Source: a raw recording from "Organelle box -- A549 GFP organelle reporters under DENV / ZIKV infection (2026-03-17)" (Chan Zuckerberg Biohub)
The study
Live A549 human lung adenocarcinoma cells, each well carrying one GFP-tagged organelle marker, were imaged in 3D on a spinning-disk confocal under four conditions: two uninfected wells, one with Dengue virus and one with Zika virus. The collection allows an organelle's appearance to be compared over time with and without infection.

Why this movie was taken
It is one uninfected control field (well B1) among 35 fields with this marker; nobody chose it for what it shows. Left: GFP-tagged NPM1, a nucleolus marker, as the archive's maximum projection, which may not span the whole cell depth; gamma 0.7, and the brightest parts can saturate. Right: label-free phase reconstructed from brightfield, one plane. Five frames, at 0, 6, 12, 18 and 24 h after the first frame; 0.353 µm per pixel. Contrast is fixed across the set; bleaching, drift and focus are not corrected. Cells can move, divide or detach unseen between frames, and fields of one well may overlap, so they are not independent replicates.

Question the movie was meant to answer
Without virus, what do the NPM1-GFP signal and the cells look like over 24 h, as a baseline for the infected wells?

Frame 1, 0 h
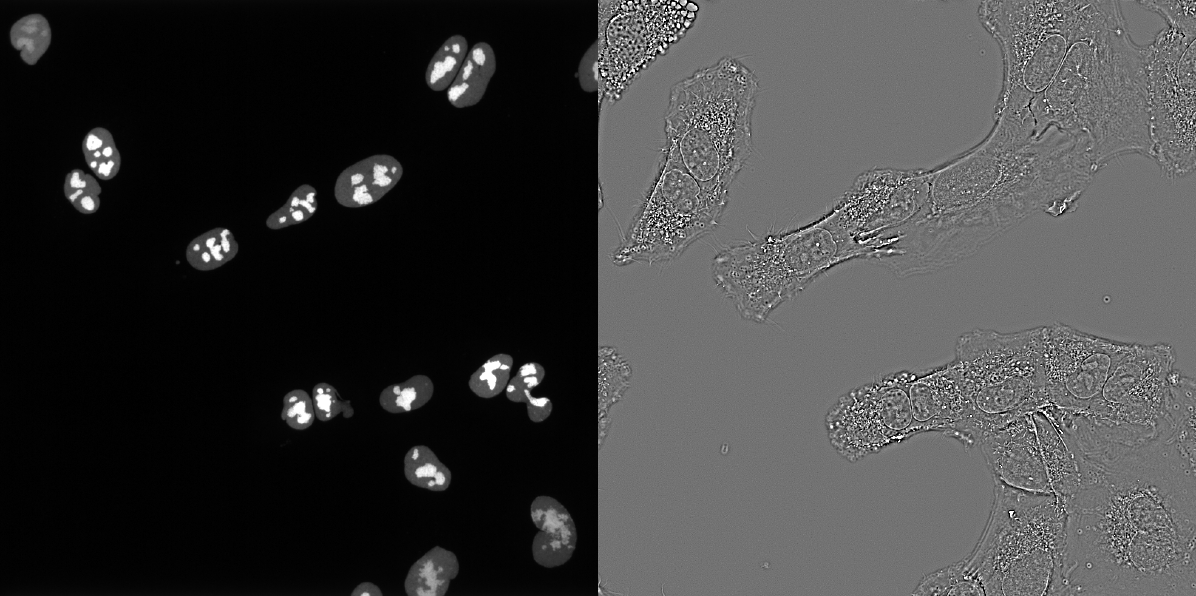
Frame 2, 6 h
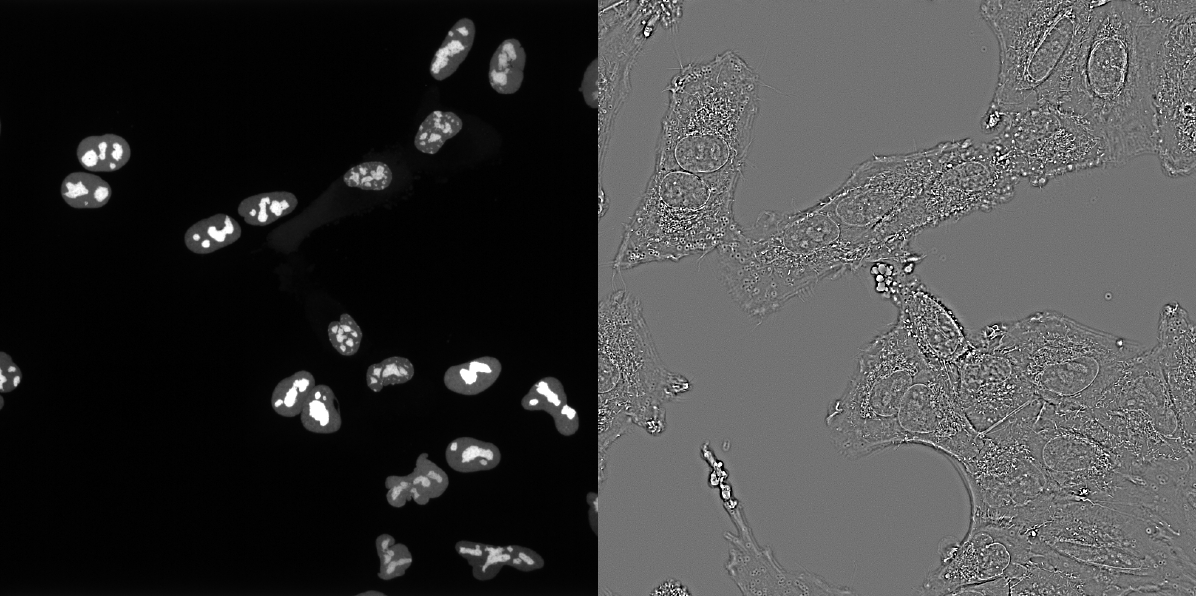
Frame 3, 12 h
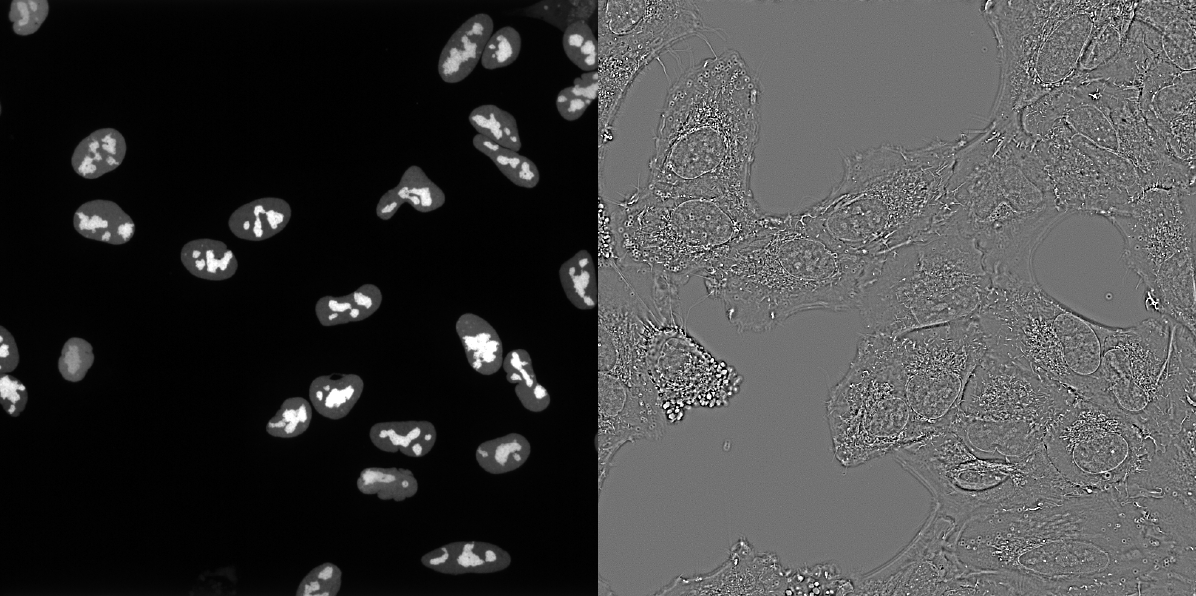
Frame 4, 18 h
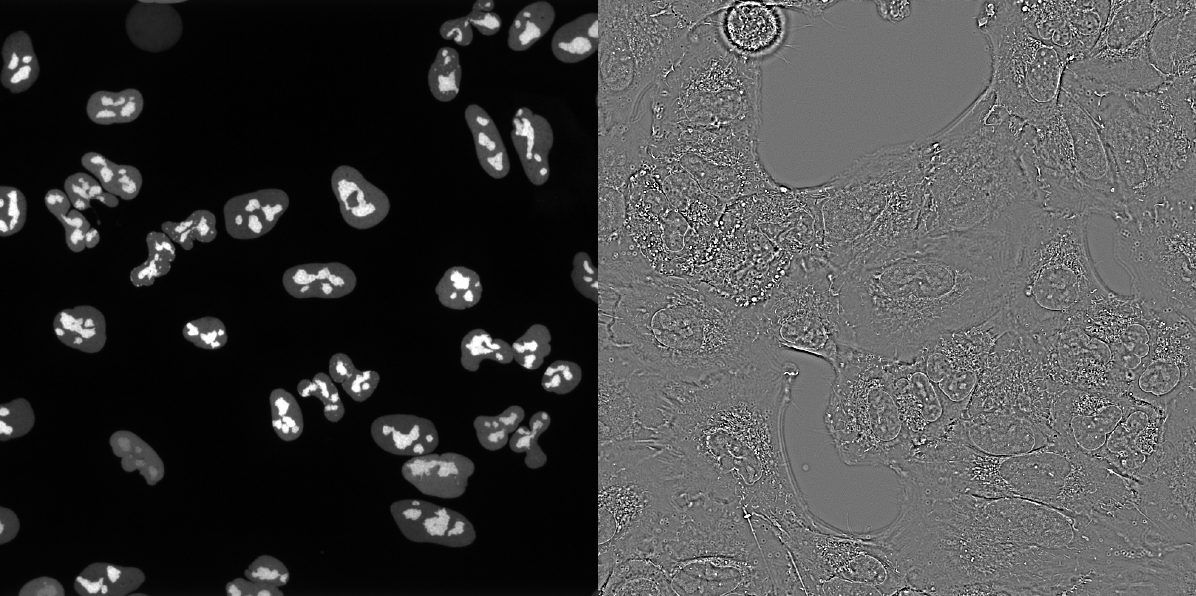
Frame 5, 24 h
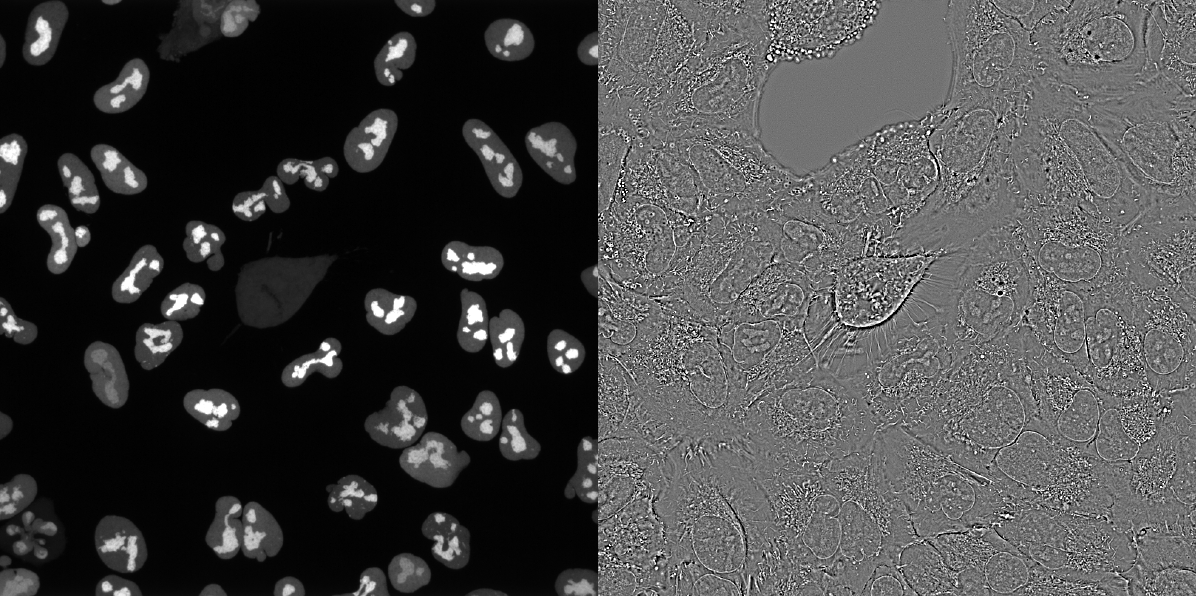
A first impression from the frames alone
The earliest-looking G1 nuclei are smoother than later ones, so lobing may not be delayed rounding. Frames: the 6 h daughters with cytoplasmic NPM1 and many specks are mostly oval. The 18 h pairs have little cytoplasmic NPM1 and more joined nucleoli, yet are strongly lobed. Inference: if every daughter re-formed lobed and then rounded, the freshest nuclei should be the most lobed. The reverse pattern suggests that lobing develops after re-formation, or arises only in some divisions. Lobed nuclei become common as the sheet fills, so crowding, lateral compression or segregation errors could contribute. Frame time and local density are confounded here.

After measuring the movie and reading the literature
Some newborn nuclei become more lobed in hours
In uninfected lung cancer cells the newest nuclei are compact though often notched, and of 13 linked automatically to the next picture six hours later, nine had a more indented outline, four changed little and none had clearly rounded up.

Needed tests that could not be run: 3D outlines, frames minutes apart, a DNA or lamin label, and separation of density from time. Cause is therefore untested, and a projection effect is not excluded.

After division NPM1-GFP lingers in the cytoplasm and in small specks before nucleoli coalesce (established knowledge), so haze plus specks marks a young G1 nucleus. The first reader contrasted smooth young nuclei at 6 h with lobed, apparently older ones at 18 h.

That contrast is there: four hazy, speckled nuclei at 0.94-0.98 solidity against a later pair near 0.87 and 0.83. But the later pair still has specks, and they are different families.

The wider wording fails. Young nuclei are not smoother than the population: 0.922 against 0.955 in the automatic set, 0.949 against 0.955 in the cleanest hand-checked set, p=0.87. Many have a notch. They merely lack extreme lobing, 0 of 20 against 26 of 332, which chance could give (p=0.38).

The direct test is to follow young nuclei. With links set by distance alone, 9 of 13 uninfected young nuclei were more indented 6 h later, 4 changed little and none became clearly rounder; other nuclei went down and up equally, 22% each. One fall is two merged nuclei (8 of 12 without it), and two come from an ambiguous dumbbell (6 of 10 without both). All 7 sister groups have a negative mean, but the four closest links alone give p=0.25. The clearest pair, in uninfected1_6, goes from 0.91 and 0.91 to 0.84 and 0.76 while growing; a nearby nucleus stays round and its sister drops from 0.91 to 0.86. In the Dengue field two of three young nuclei stayed smooth.

So the youngest visible stage is not usually the most lobed, and indentation often increases afterwards. Against a one-way story, 11 of 16 strongly lobed nuclei scored rounder at the next frame. Wrong links and regression to the mean inflate that, but later rounding may be real.

Crowding is weakly supported: three strongly lobed nuclei in the sparse 6 h field, no steady rise (0/15, 3/13, 1/20, 6/30, 3/34), weak correlation.

Maximum projection could hide lobes in tall young cells and reveal them on flattening.

The record reports none of this. Nearest in print is the fall in solidity during exit from slippage in RPE-1 tetraploids, with diploids stable; blebs also form from normal nuclei after mitosis. What is left is a small further case in untreated A549 cells.

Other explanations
(1) Projection (about 15% as the whole account, may contribute): lobes stacked in depth in a still-tall early cell are hidden and appear as it flattens. Area of most linked nuclei grows. No z-stack, so not excluded. 
(2) Link and mask errors (about 10%): merged, split or wrongly linked nuclei. One merged and some doubtful links found; excluding the merge leaves 8 of 12. Against: the same procedure gives balanced changes in 204 other nuclei. 
(3) Crowding as main cause (about 5%). For: weak negative correlation. Against: three strongly lobed nuclei at 6 h in a sparse field; no steady rise. Density, time and number of recent divisions are confounded, so not properly testable here. 
(4) Every daughter is most lobed at birth and only rounds up: against it, 0 of 13 linked fresh nuclei rose by >0.02. A lobed phase earlier than the haze stage, and rounding after a lobed stage, remain possible (11 of 16 lobed nuclei scored rounder next). 
(5) Segregation error or polyploidy in some divisions: not testable without DNA label. 
(6) NPM1-GFP or light effects: no untagged control.

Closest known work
NEAREST: PMC13672370 (opened, passages): live RPE-1 H2B imaging; circularity and solidity stay stable in diploid early G1 but fall during mitotic exit in newborn tetraploids after slippage, with a microtubule contribution. Same: solidity falls after re-formation. Differs: induced tetraploids, DNA label, time-resolved. 
PMC13761373 (opened, passages): MEF blebs form from normally shaped nuclei, typically within 12 h after mitosis, and mostly persist to the next mitosis. The authors separate blebs from broad lobulation. 
PMC10308086 (opened, passages): states that nuclei are rounded right after mitosis and shapes come from cumulative later deformation; mathematical model. 
PMC4350100 (opened, passages): YB-1 knockdown gives lobulated nuclei through faulty envelope reassembly at telophase; opposite timing. 
PMC7072206 (abstract only): excess TPX2 disturbs nuclear re-formation. 
PMC13650492 (abstract only): nuclear wrinkles increase with density in MCF10A. 
LEFT AS NEW: only that a similar fall is seen in untreated A549 NPM1-GFP cells, in a small sample.

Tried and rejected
DENV_4: two very smooth fresh nuclei at 6 h seemed to become lobed by 12 h, but smooth nuclei lie nearer and automatic linking picks those (0.962->0.951, 0.958->0.969): evidence against a universal rule. Main 6->12 h hand links: several candidates per daughter; automatic links include one merged object. Uninfected1_2 dumbbell, 240-254 µm2, could be one lobed nucleus or two joined daughters; it supplies two of the nine falls, so a strict count without it and the merge is 6 of 10. ZIKV_3 grape-like cluster: infected, beside lobed neighbours, not counted. The first solidity table merged touching nuclei and was not used. Watershed masks can split lobed or miss merged nuclei.

